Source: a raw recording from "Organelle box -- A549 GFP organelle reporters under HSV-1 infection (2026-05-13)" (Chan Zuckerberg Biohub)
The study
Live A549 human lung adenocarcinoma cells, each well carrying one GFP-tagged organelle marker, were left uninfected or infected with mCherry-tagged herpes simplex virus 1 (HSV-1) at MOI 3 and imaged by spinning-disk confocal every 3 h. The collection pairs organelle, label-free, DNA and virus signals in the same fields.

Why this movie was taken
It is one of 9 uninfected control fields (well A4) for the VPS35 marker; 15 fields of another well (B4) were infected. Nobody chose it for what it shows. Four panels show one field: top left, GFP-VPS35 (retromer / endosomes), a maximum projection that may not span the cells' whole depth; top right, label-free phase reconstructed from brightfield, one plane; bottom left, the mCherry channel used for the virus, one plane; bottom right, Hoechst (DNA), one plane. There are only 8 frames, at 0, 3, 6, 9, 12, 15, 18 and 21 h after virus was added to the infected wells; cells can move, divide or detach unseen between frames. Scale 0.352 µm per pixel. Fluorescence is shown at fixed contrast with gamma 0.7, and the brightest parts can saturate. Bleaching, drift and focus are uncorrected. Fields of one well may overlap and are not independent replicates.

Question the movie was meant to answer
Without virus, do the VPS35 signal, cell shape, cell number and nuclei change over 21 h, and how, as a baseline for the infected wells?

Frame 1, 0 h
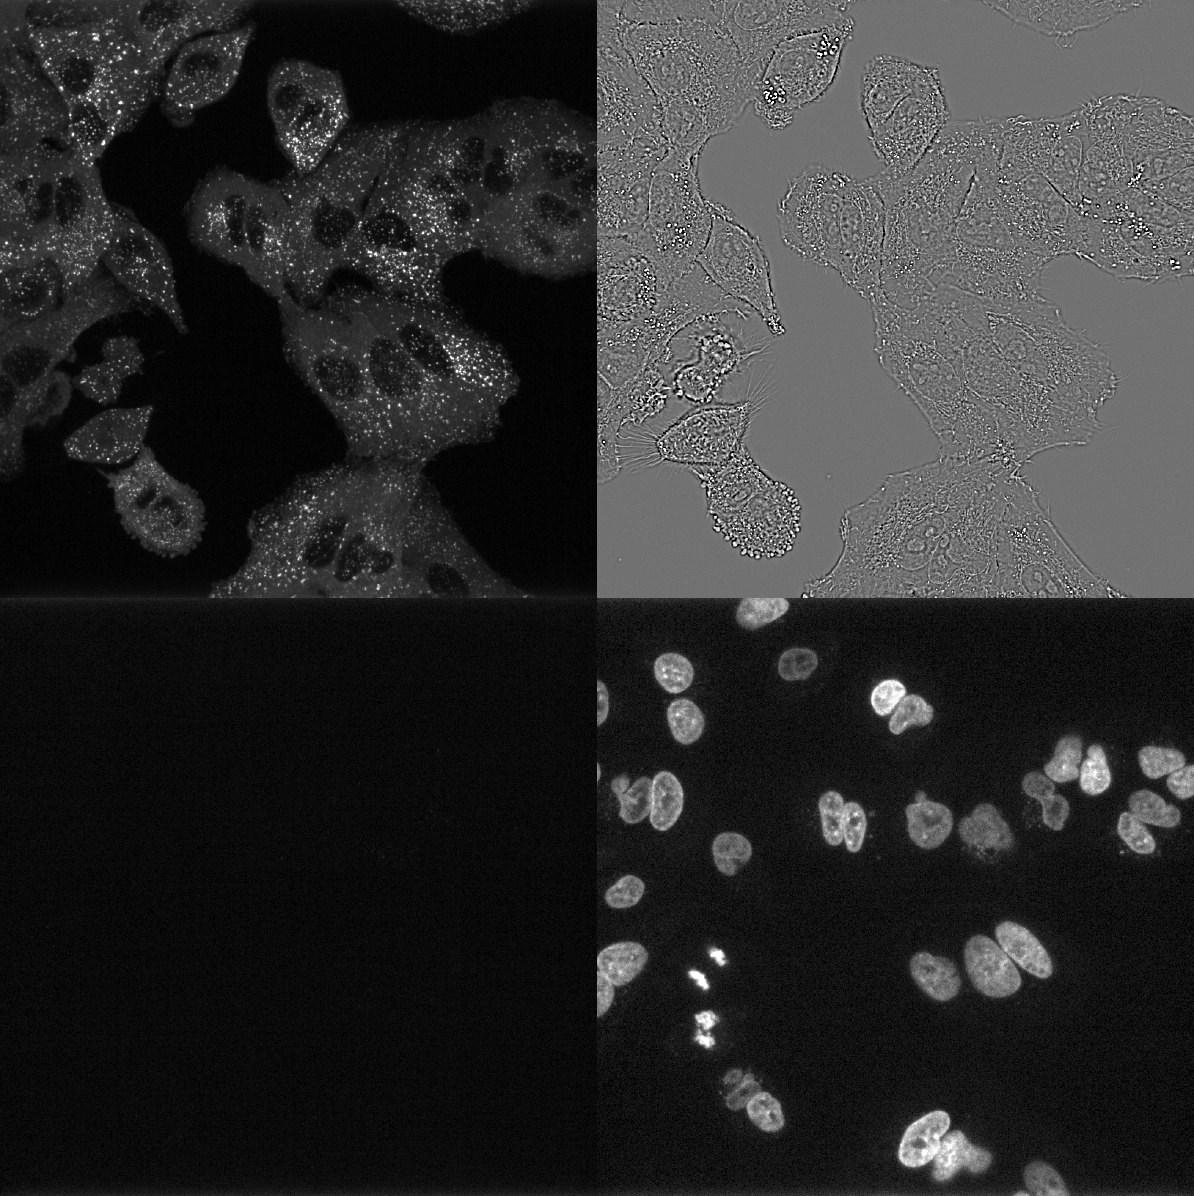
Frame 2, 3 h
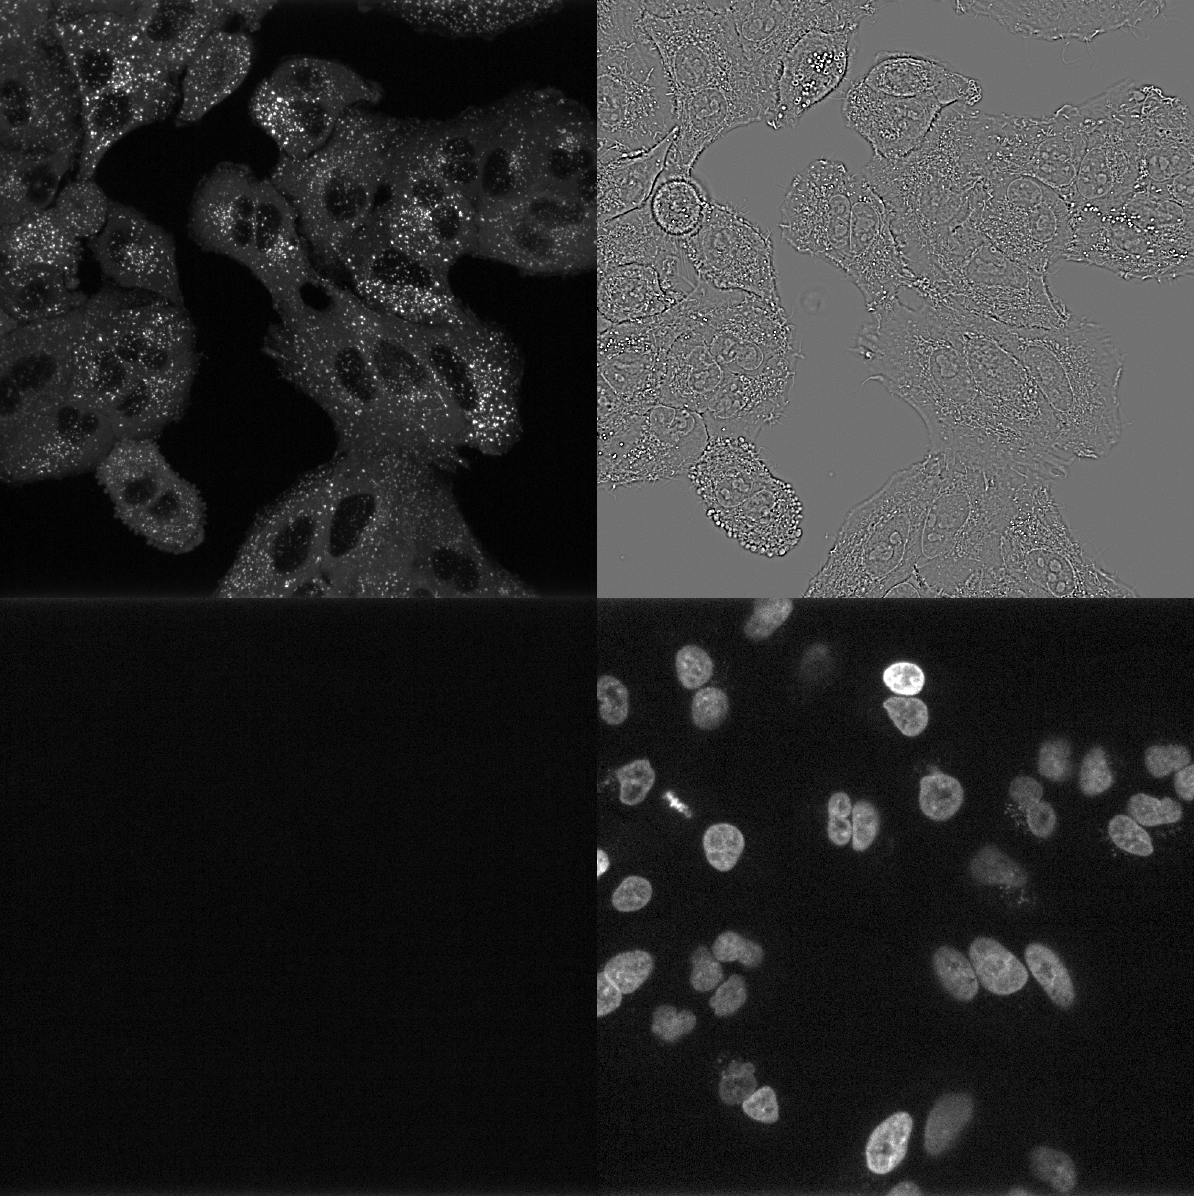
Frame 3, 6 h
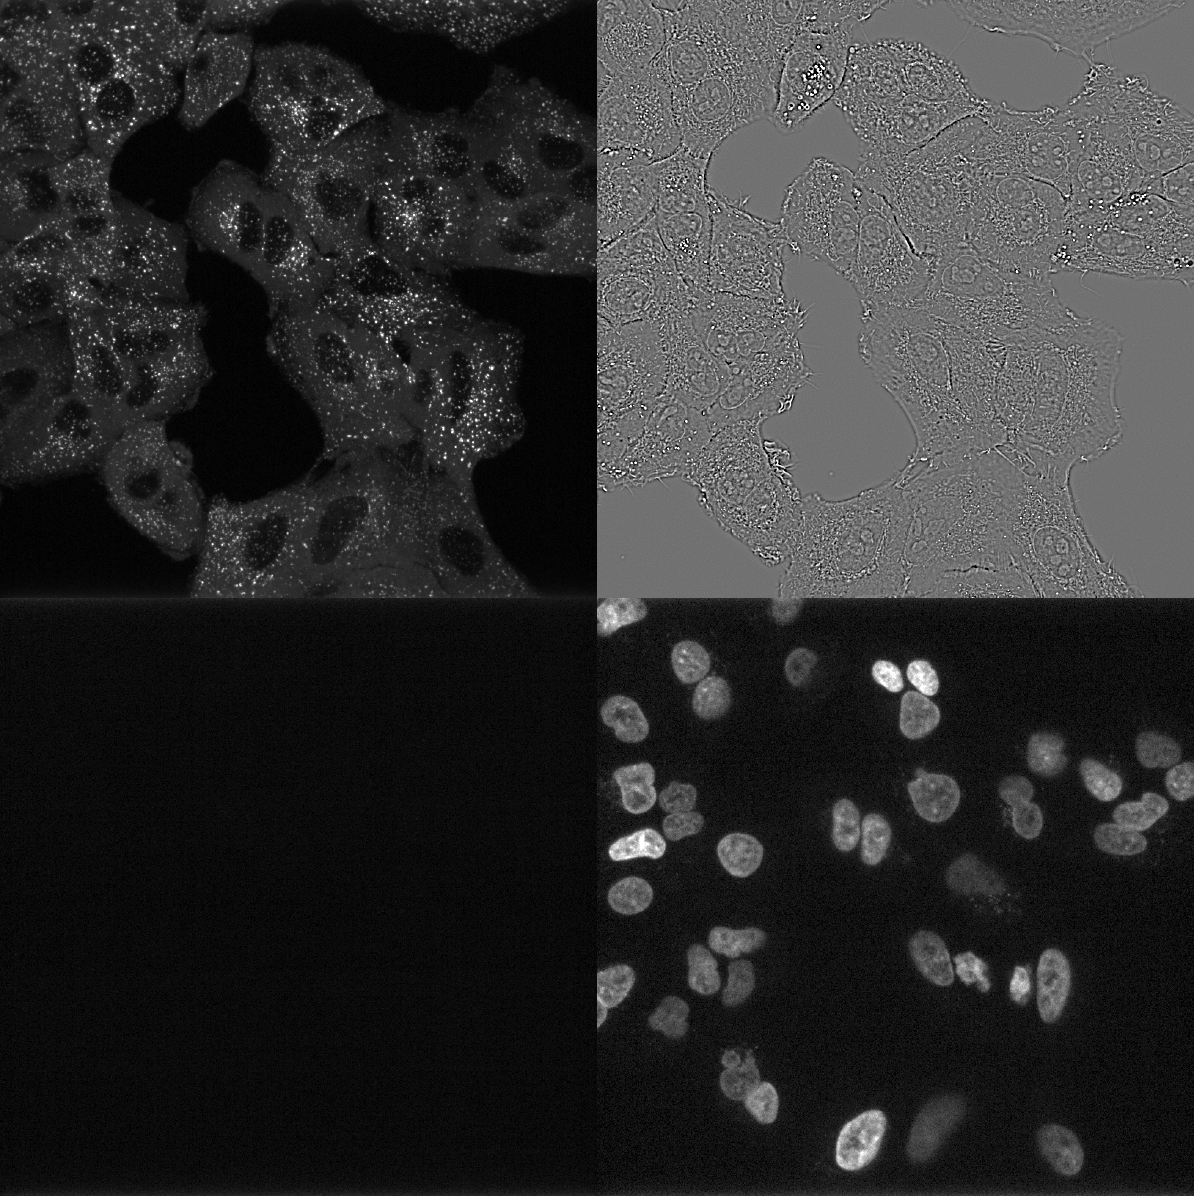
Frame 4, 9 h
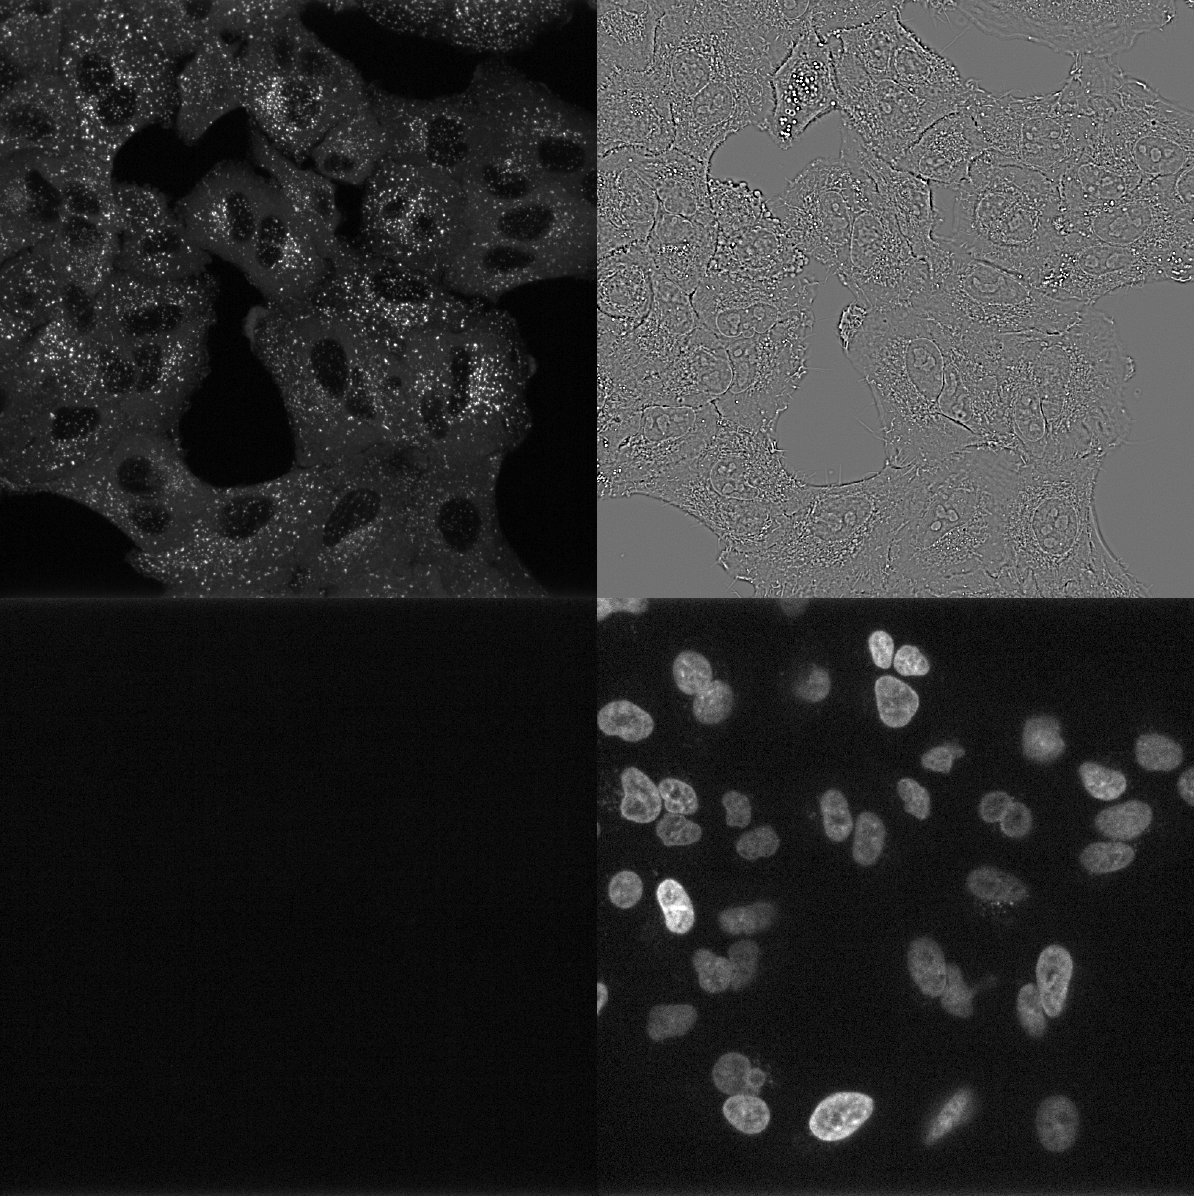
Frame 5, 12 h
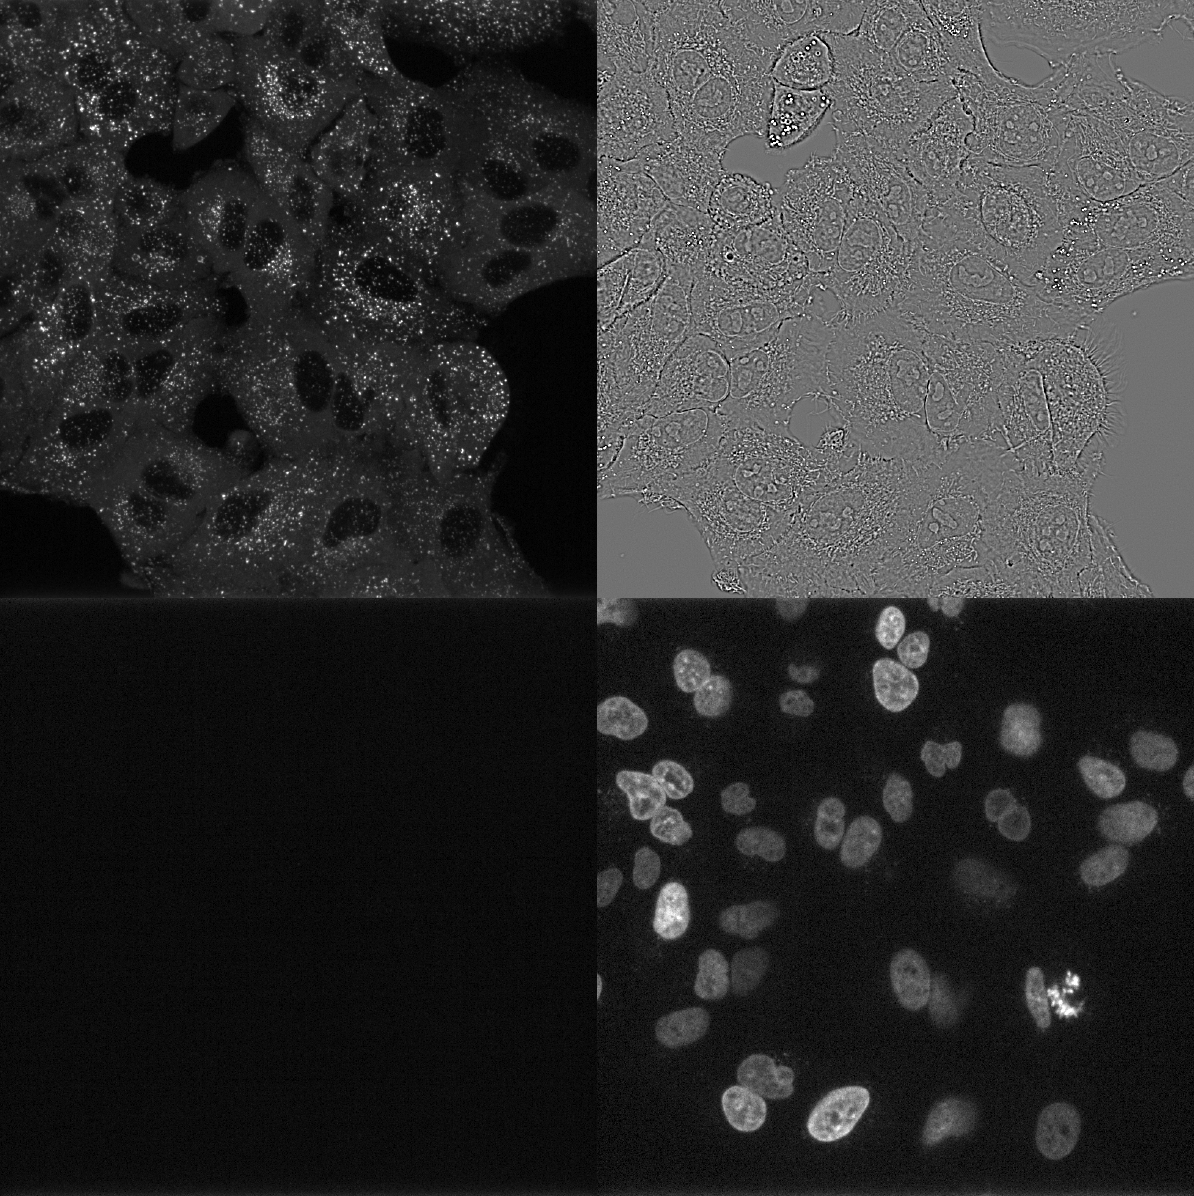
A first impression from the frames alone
Cells with extranuclear Hoechst specks also seem rich in VPS35 endosomes, with faint nuclei that have not clearly divided. Seen: the clearest Hoechst specks lie around the large faint nucleus and, less strongly, beside the touching pair. By position, these cells also hold some of the densest perinuclear VPS35 puncta, forming rings at about 9-21 h. The large faint nucleus stays single from 0 to 21 h while many neighbours divide. It dims sharply between 0 and 3 h, yet the specks stay sharp. Known: Hoechst can be exported by transporters, weakly basic compounds can gather in acidic organelles, and A549 cells differ in Hoechst efflux. Inference: these cells may form a slow-cycling, endolysosome-rich state that traps dye in vesicles at the expense of nuclear stain. Individual specks need not match retromer puncta if the dye is in lysosomes. Mitochondrial DNA, mycoplasma and a nucleus above the imaged plane are alternatives. The association rests on two or three cells judged by eye.

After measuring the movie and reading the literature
Blue specks near faint nuclei look like lysosomes
In uninfected lung cancer cells, one large cell with a faint nucleus does carry blue specks among dense endosomes, but across four control fields of one well this pairing is weak and inconsistent, and because the specks also glow faintly red they look more like autofluorescent lysosomes (not tested directly) than DNA dye drained from the nucleus.

The tests that would settle what the specks are (an unstained well, a lysosome marker, a Hoechst z-stack) cannot be run on these movies. What follows is therefore about pattern, with the identity inferred.

The first reader saw blue specks outside the nucleus in cells that seemed rich in VPS35 endosomes and had faint, undividing nuclei. This holds for 1 cell. The cell with the large faint nucleus has specks in most frames, ranks in the top four for perinuclear VPS35 in 7 of 8 frames, has one of the five dimmest nuclei in 8 of 8, and stays single. With a different mask its ranks are lower. The specks are real signal.

It does not extend to a group. The touching pair has visible specks but average speck scores at 0-9 h, and by 18 h it is two cells with a border between them. The upper-left nuclei with specks at 21 h are bright. Across the four control fields the correlation with VPS35 averages 0.01 to 0.30 by one score, which returns about 0.5 for a planted effect, and -0.13 to 0.16 by a second. Across 86 tracks it is nil. One score linked specks with dim nuclei in three fields (-0.11 to -0.33), but it is biased near bright nuclei; with a ring farther out the link is gone (0.02 to 0.24, null -0.04 to 0.14).

The dimming from 0 to 3 h is partly field-wide: median 0.80, with 5 of 18 nuclei at 0.60 or less, against 0.54 for the large nucleus. Hoechst is one plane, so a change of height or spreading can dim a nucleus without dye loss. Not dividing in 21 h does not show slow cycling (inference).

The specks carry a faint red signal in these virus-free cells: positive in 27 of 28 frames over four fields after the camera pattern is removed, and in 22 of 28 specks of the large cell. Bright nuclei and VPS35 puncta without specks leave none, so bleed-through does not account for it. Few single specks are clearly red (1-3%), so many could still be trapped Hoechst. Specks touch VPS35 more than displaced positions do in 3 of 4 control fields, but most do not overlap it, and the GFP projection blurs this test.

Autofluorescent lysosomes fit best (about 0.55, inferred); Hoechst in acidic vesicles is the main rival. Hoechst-dim A549 cells are known from flow cytometry (PMC2234429). No source paper exists. The practical point is a caution: in all four control fields of this well, blue perinuclear specks occur without virus.

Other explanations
1. Hoechst trapped in acidic vesicles, without loss from the nucleus (about 0.27 as main cause). For: perinuclear, beside VPS35, more specks detected later. Against: does not by itself explain red emission, though it could for specks with none. Needs LysoTracker or an unstained well: not available.
2. Slow-cycling, endolysosome-rich state that traps dye at the nucleus's expense (first reader; about 0.05). For: 1 cell fits on all counts. Against: no link with VPS35 across 86 tracks, none with nuclear dimness after bias is removed, bright upper-left nuclei have specks, the pair became two cells, and 21 h without division is not unusual. Needs EdU or senescence markers: not available.
3. GFP bleed-through into Hoechst (below 0.03). Hoechst at VPS35 puncta does not rise with their brightness in five bins. Limit: GFP is a projection, Hoechst one plane.
4. Mitochondrial DNA or mycoplasma (about 0.07). Punctate, but red signal and few per cell are against. Not excluded.
5. Engulfed apoptotic DNA (about 0.03). No debris near the large cell.
6. Camera fixed pattern shared by channels: excluded (background correlation -0.002 to 0.002).
7. ABCG2 efflux as cause of the faint nuclei only: untested.

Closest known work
Nearest opened: PMC2234429, A549 side population sorted by low Hoechst, ABCG2 mRNA up about 2.5-fold. Same: A549 cells differ in Hoechst. Differs: flow cytometry, no vesicles, no retromer. Left as new: only the description of blue-and-red specks near VPS35 endosomes in uninfected A549, of a known kind.
PMC6199859 (opened): staurosporine-induced large flat A549 cells that hardly divide. Differs: drug-induced; no specks or VPS35.
PMC11468280 (opened for passages): live Hoechst imaging; warns of nuclei in different focal planes; no speck passage found.
PMC6625982 (opened): no mention of Hoechst; not relevant.
Abstracts only, not opened: PMC6000669 (side population about 5.93% of A549), PMC10740933 (lipofuscin granules from incomplete lysosomal digestion), PMC7920313 (autofluorescent glioblastoma cells), PMC7674423 (Hoechst is protonatable, with charge-dependent emission).

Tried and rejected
The fixed-ring 5 SD count missed visible specks of the large cell at 3 h, so a signed tail score was used. That score proved biased against bright nuclei, and red at blue troughs was below zero (-0.13 to -0.57), which hinted at a shared camera pattern. Both were retested in a check: with the fixed pattern removed, troughs are at zero (-0.07 to 0.10) and specks stay red; with the farther ring the link to dim nuclei goes. Cell-frames with at least 2 specks had nuclei at 1.12 vs 0.98 of median and speck-rich tracks had brighter nuclei (rho 0.30, p 0.005), but nearness to bright nuclei may inflate these counts, so I no longer use them as evidence. Of 29 red-only peaks, 20-36% in the three fields with more than one had Hoechst above 3 SD, so many red peaks are not specks. Tracks are nearest-neighbour and may switch; the large cell was matched by hand positions. Projection and single planes: GFP projection can place VPS35 puncta over specks that lie at another depth and thins the overlap estimate; the single Hoechst plane can make a nucleus look dim and specks come and go. Gamma 0.7 and reduced size alter amplitudes, not the rank tests. Two plotting scripts failed and were redone. Whether the pair's separation was mitosis or late parting of sisters cannot be told at 3 h spacing.

